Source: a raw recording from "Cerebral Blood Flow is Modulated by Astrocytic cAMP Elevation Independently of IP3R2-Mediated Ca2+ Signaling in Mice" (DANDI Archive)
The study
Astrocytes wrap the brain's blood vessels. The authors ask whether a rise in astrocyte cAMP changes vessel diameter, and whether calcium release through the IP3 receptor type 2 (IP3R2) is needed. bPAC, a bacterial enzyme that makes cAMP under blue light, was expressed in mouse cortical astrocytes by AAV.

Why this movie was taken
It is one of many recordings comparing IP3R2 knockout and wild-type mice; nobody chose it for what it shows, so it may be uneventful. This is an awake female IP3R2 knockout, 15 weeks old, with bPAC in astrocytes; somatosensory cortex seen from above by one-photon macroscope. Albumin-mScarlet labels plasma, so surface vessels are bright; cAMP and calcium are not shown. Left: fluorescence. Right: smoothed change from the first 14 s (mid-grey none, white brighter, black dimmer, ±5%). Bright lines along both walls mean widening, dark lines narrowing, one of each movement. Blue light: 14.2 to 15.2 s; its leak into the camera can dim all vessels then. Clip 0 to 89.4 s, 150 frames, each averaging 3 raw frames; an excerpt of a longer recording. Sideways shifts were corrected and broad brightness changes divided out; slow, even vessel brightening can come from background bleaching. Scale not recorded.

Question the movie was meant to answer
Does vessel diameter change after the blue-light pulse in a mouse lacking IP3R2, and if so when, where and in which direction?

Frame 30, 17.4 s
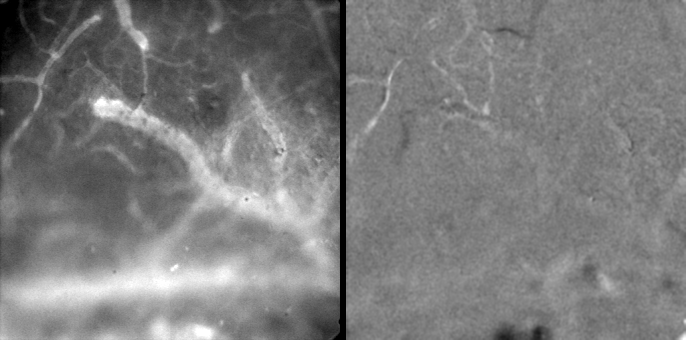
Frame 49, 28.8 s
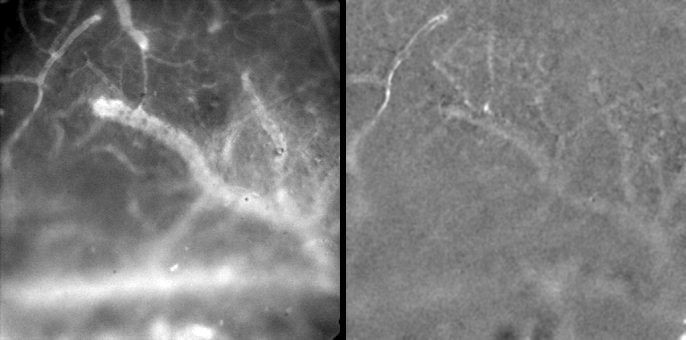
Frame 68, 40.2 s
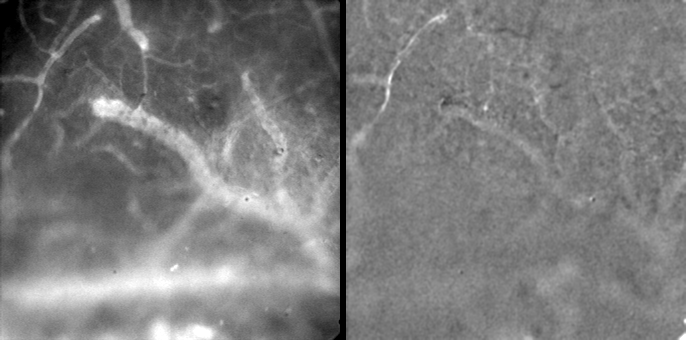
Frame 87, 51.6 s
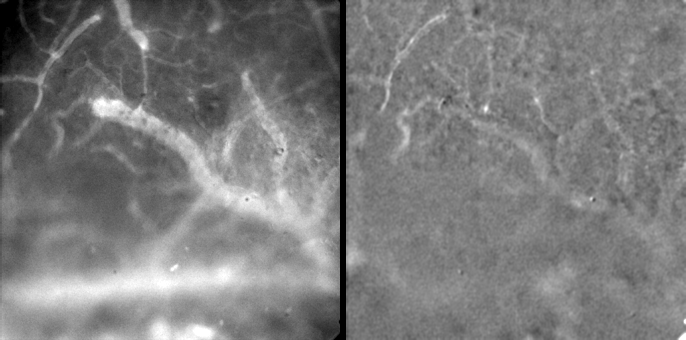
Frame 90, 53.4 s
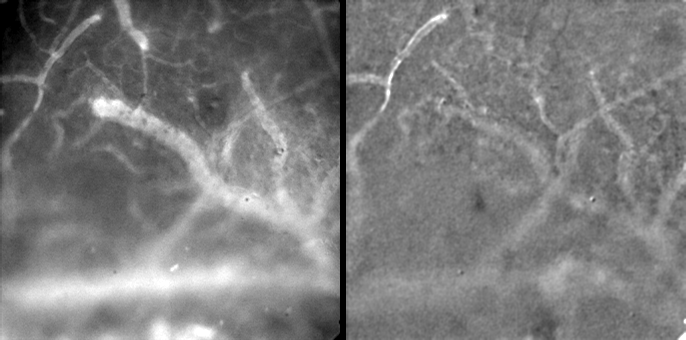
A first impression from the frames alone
Two dilation modes: a sustained widening of the slender arteriole alone after light, and brief events shared by both arteries. Seen: from about 20 to 47 s the slender arteriole stays bright with paired wall lines at 22.8, 25.2, 27.6, 28.8, 37.8, 43.2 and 45.6 s, while the crossing artery is near baseline in those frames and joins clearly only at 30.6 s. At 15.6, 53.4, 67.8, 76.8, 78.6 and 84.0 s both arteries widen, and most of these events come with a dark patch below the trunk and dark marks beyond the band. Inference: the shared events may reflect arousal or movement, while the plateau in one arteriole may be a separate local process. The plateau follows the pulse and lasts about 30 s, so it is the part of this record most compatible with an IP3R2-independent astrocyte cAMP effect; the early peak is less so. Alternative: the crossing artery is stiffer or blurrier, so only large events show in it. Weak dark marks beyond the band also persist during the plateau, so the separation is not clean.

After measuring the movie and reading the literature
One artery stayed wider after a light flash
In one of six recordings, and not clearly in a second recording of the same mouse, a small brain artery and its side branch stayed about 8% wider for roughly half a minute after a blue flash while a second artery joined only in brief shared widenings; the cause is untested.

What decides the cause cannot be tested here: there are no no-light or bPAC-negative recordings, and only 14 s precede the flash. The one other recording of this animal, at another focus, does not clearly repeat the plateau. It is clear in 1 of 6 movies.

What is seen: the slender artery widens with the crossing artery at 15-17 s, dips, then holds a raised diameter at about 19-52 s. Its proximal stretch is 8.3-9.4% wider at 20-47 s and +2.3% at 57-64 s on raw fluorescence; the side branch is 7.4-8.4% wider, then +4.9%. The crossing artery stays at 0.03-0.04% in the plateau but reaches 0.26-0.59% in shared events. A plateau-minus-trough map shows the slender artery and side branch, not the crossing artery.

How strong: after removing the crossing trace at its fast-change scale, 0.45-0.62 units remain, or 0.62-1.00 of fast SD; artery pairs in the other five movies give at most 0.41. Measured only against the later trough the excess falls to 0.26-0.46.

What speaks against it: a thin feeder of the crossing artery's own tree has a comparable relative excess (0.76) which barely reverses, so the slender artery is not alone and part of the effect may be a persistent brightness step, as in the trunk. The bootstrap intervals exclude zero in unrelated pairs too, so they do not prove a difference. Fast fluctuations keep the same slope between arteries throughout, so these are a slow offset and a fast shared signal, not two exclusive modes. The distal stretch hardly widened.

Processing: frames average three raw frames (0.6 s), which cannot make a 30 s plateau; broad brightness division and a 14 s baseline can shift slow levels and exaggerate steps, but would not by themselves give a reversal in one artery and its branch. The excerpt hides what happens before and after.

Ordinary slow local tone is my first choice (about 50%), size or blur next (20%), local cAMP 15%. Nearest opened work, PMC10487464, shows the early dilation without opsin; PMC7556878 describes territory differences and autonomous oscillation. The source paper could not be found. What is left is one slow, branch-limited episode worth checking in repeats.

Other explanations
1. Local IP3R2-independent astrocyte cAMP dilation (about 15%). For: follows light, lasts about 35 s, dataset title reports such a general effect. Against: 0 of 5 other bPAC movies show a clear plateau, including the same artery; no cAMP readout or control.
2. Size, blur or threshold: the crossing artery takes part too weakly to see (about 20%). For: a thin feeder of its own tree shows a comparable excess in units of fast SD; the fast slope is unchanged. Against: small shared events are detected in it; linear scaling leaves 0.45-0.62 unexplained.
3. Optical: focus, bleaching or background step (about 10% as the whole account; likely for part of it). For: trunk and sharpness steps persist after light, and the feeder's excess hardly reverses. Against: the slender plateau does reverse, and width grew on raw fluorescence in two stretches.
4. Direct photodilation of smooth muscle (PMC5290324; about 5%). Against: reported as fast and in surface arterioles consistently; light energy here unknown.
Early peak at 15-17 s, a separate matter: likely response to seeing the flash, since control mice dilate as much (PMC10487464); also present in WT 16130419, but not in WT 16130403.

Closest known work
Nearest opened: PMC10487464 (passages read): awake mice, thinned skull, albumin-mScarlet, blue LED; arterioles dilate for about 10 s with or without the opsin, and fluctuate spontaneously. Same: method, early peak. Differs: Gq not cAMP, 3 s light. Left as new: only a longer one-territory plateau, in one recording.
PMC7556878 (passages read): sustained dilation in locomotion, vessel-autonomous oscillation, territory differences. No light or cAMP manipulation of this kind.
PMC5290324 (passages read): blue light dilates arterioles in naive mice.
PMC6981284 (passages read): brief startle does not raise astrocyte cAMP, prolonged vigilance does; no vessel data in the passages.
PMC9780254, PMC3681769 (abstracts only, not opened): late component of functional hyperaemia; CBF responses preserved in IP3R2 KO.

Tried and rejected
Width fits for crossing artery and middle slender stretch: unstable. Regression on late or all frames: residual depends on frames chosen, replaced by slope from 3 s differences. Pixel regression: collinear terms, qualitative only. Maximum 15 s residual: does not single out the plateau. 15 s block means: main range 1.02 (slender) and 1.31 (feeder), others 0.21-0.66, so the feeder drifts most. Block-bootstrap intervals: exclude zero in other pairs too, not used as significance. Poorly placed traces (16130419 A, 16130403 B, 16130434 C) dropped.

